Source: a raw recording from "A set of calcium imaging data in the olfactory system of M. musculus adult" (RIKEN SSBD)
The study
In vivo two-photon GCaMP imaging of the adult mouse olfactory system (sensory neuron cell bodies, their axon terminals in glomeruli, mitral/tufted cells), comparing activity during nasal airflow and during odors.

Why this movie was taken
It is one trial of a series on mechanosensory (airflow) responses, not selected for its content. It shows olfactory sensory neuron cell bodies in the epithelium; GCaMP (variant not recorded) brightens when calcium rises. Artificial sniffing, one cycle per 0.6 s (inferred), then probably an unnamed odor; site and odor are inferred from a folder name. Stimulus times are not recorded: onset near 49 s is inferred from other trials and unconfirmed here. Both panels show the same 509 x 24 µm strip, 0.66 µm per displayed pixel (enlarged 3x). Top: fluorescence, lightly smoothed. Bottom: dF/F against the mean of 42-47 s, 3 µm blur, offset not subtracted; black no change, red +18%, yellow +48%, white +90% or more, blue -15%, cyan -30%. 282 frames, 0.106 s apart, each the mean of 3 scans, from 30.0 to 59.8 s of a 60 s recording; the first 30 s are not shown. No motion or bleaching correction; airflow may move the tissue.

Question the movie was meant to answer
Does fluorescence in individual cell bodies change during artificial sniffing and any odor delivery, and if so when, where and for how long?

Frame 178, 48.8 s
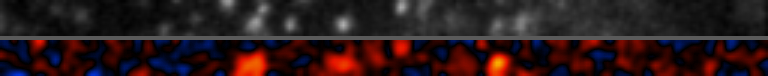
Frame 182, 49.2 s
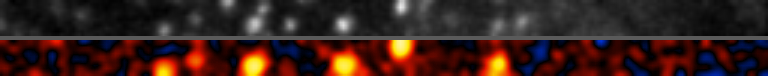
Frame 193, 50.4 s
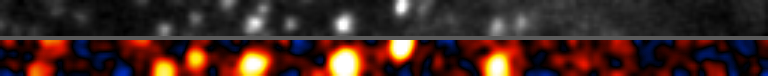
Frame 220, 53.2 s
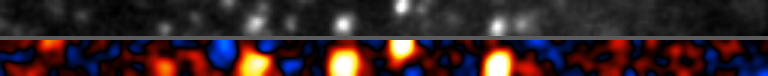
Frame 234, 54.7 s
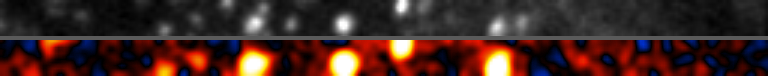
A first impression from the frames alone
Onset, size and peak time of the response are graded by position along the epithelium. The responders are ordered in space. The dim soma starts at 48.3 s. The strip-edge soma, partner and pair's lower cell, next along the strip, follow at 48.7-48.8 s. The far-end soma and its faint neighbour join at 49.0 s and the outermost edge cells at about 49.1-49.8 s. Peak size falls the same way, from about 170% through 100-115% to 40-70% and then 20-30%. Peak time also shortens from the dim soma to the faint neighbour, although the outermost edge soma breaks this trend. The notes explain the order by each cell's sensitivity and do not mention position. A local gradient of odor, airflow shear or mucus access could contribute. The apparent spread, roughly 200 µm in 0.7 s, is far slower than nasal air and faster than lateral diffusion in mucus would normally be, so simple transport is unlikely. With eight cells, chance ordering of receptors is possible, and weak responses cross detection later. The strip-edge soma and partner do not keep strict order.

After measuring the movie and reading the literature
Start times do not simply follow cell position
In one row of seven measurable mouse smell-sensing nerve cells, the same in four trials, five cells start brightening early and two start a fraction of a second later, but one weak early cell lies beyond the two late ones, so start time does not simply follow position; the cause was not tested.

The decisive tests, another field, a second odor, reversed flow and recorded sniff times, cannot be run on these files. What follows is a description of seven cells in one strip, repeated in four trials; the cause is untested.

The first reader saw onset, size and peak time of the odor-time response graded along the epithelium. Size is graded: peak dF/F correlates with position (rho 0.93, n=7), and absolute rise does too (0.82). Threshold onset is also ordered (rho -0.79, p 0.048). Peak time is not (0.32, p 0.50). The repeats agree, which shows the pattern is stable, not that position causes it.

Weak cells cross a threshold later, so I scaled each trace to its own peak. Timing then no longer correlates significantly with position at any level (p 0.07-0.84), although seven cells give little power. More directly, the fraction of peak reached before 48.85 s is unrelated to position (rho 0.07 in five windows). Five of seven cells have begun; two, at 109 and 129 um, have not. One early cell, at 36 um, lies beyond those two (17% of peak, z 5.1). None of 309 cell-free control regions reaches that value, and it remains after subtracting its neighbours (z 4.1-4.5). Its late threshold crossing is what its size predicts. A strictly monotonic gradient in onset does not fit that sequence.

This rests on one weak cell, seen clearly only in the four-trial mean. Without it the other six are still ordered (rho -0.83 for threshold onset, -0.71 and -0.77 for 10% and 20%). Steepest-rise times lean the same way (rho -0.59, p 0.17). A test I first used to exclude a sweep proved insensitive and is withdrawn. The far-end cell's delay is only about 2 SD from the slowest early cell; the faint cell's is firmer. A gradient is therefore less likely (about 12%), not excluded.

The late pair then rise fastest and decay first. Their delay, 0.35-0.6 s, is about or under one 0.6 s cycle, so they may have missed the first effective sniff; sniff times would be needed to say so. Cell-specific sensitivity and kinetics, probably from different receptors, is the simplest reading (about 70%). A local patch of poor access is possible (about 10%).

Frame averaging limits timing to about 0.1 s and the offset makes dF/F sizes uncertain, but neither produces an early, late, early order.

Latency differences between neighbouring sensory neuron bodies are known (PMC9354957); turbinate-scale response gradients do not follow odor sorption (PMC6826284). The probable source paper was not readable. Little is left as new.

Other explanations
1. Position gradient of odor, shear or mucus access: about 12%. For: size (rho 0.93) and threshold onset (-0.79) follow position; without the edge cell six cells remain ordered (3 SD rho -0.83); steepest-rise times lean the same way (rho -0.59, p 0.17). Against: the edge cell (z 5.1), early fraction rho 0.07. A size-only gradient is not excluded.
2. Local patch of poor access around the late pair (20 um apart): about 10%. For: adjacent, similar kinetics. Against: they rise fastest once started. Not excluded.
3. Threshold artefact alone, all onsets equal: about 5%. Accounts for the edge cell. For the late pair, every early shape predicts 9-16% of peak in the window against 2% and -2% seen; no resampled baseline reproduced this, but those baselines overlap (about 30 independent windows), so the P of 0.000 overstates it.
4. Motion, averaging or other causes: about 3%. Duplicate frames absent; registration SD 0.03-0.19 px. Sniff-locked brightness and motion occur in non-responders too. Scan order cannot give 0.4 s at 28 Hz.

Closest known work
Nearest, opened: PMC9354957 (Zak 2022), 410 OSN somata in one field; 'the waveform and response latency varied from cell to cell'. Same: cell-to-cell latency differences among somata to one odor, repeatable responses. Differs: freely breathing, methyl tiglate; no analysis by position in the passages read. Left as new: only a description of seven cells in which order is not monotonic with position.
PMC7335155 (opened, passages): OSN soma tuning; no latency by position in those passages.
PMC6826284 (opened, passages): mouse EOG response gradients do not correlate with local odor sorption; turbinate scale, not single cells.
PMC3118157 (opened, passages): reviews imposed versus inherent patterning.
PMC6597857 (opened, passages): inhalation-linked latency diversity in the bulb, including OSN terminals; not somata.
PMC6397951 (abstract only): glomerulus-specific onset latencies.

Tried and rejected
Centroid test for a sweep: withdrawn, insensitive. Steepest-rise time as a replacement: single-trial scatter up to 0.6 s, inconclusive. Exponential onset fits: tau hits its bounds. Single-trial 10% crossings: unreliable in weak cells (faint195, movie 66: 47.75 s). Pre-odor 1.67 Hz phase as flow arrival: non-responders split the same way, so probably motion. Threshold-onset artefact as the full answer: does not account for the late pair. w37: not timeable. A check failed and was rerun. The early window was chosen after seeing the traces, so five windows were then tried, all with the same order; p values are uncorrected for the number of measures.

Could processing have made it? Three-scan averaging (0.106 s) and light smoothing limit timing to about 0.1 s; they act alike on all cells. The four-trial average is needed to see the edge cell (single-trial z 1.3-4.7), but the sign is the same in all four. The fixed offset makes dF/F sizes uncertain, especially the dim soma; onset scaled to peak does not depend on offset, and gamma hardly matters. The thin strip is an excerpt: two cells touch its edge, and cells above or below were not sampled.

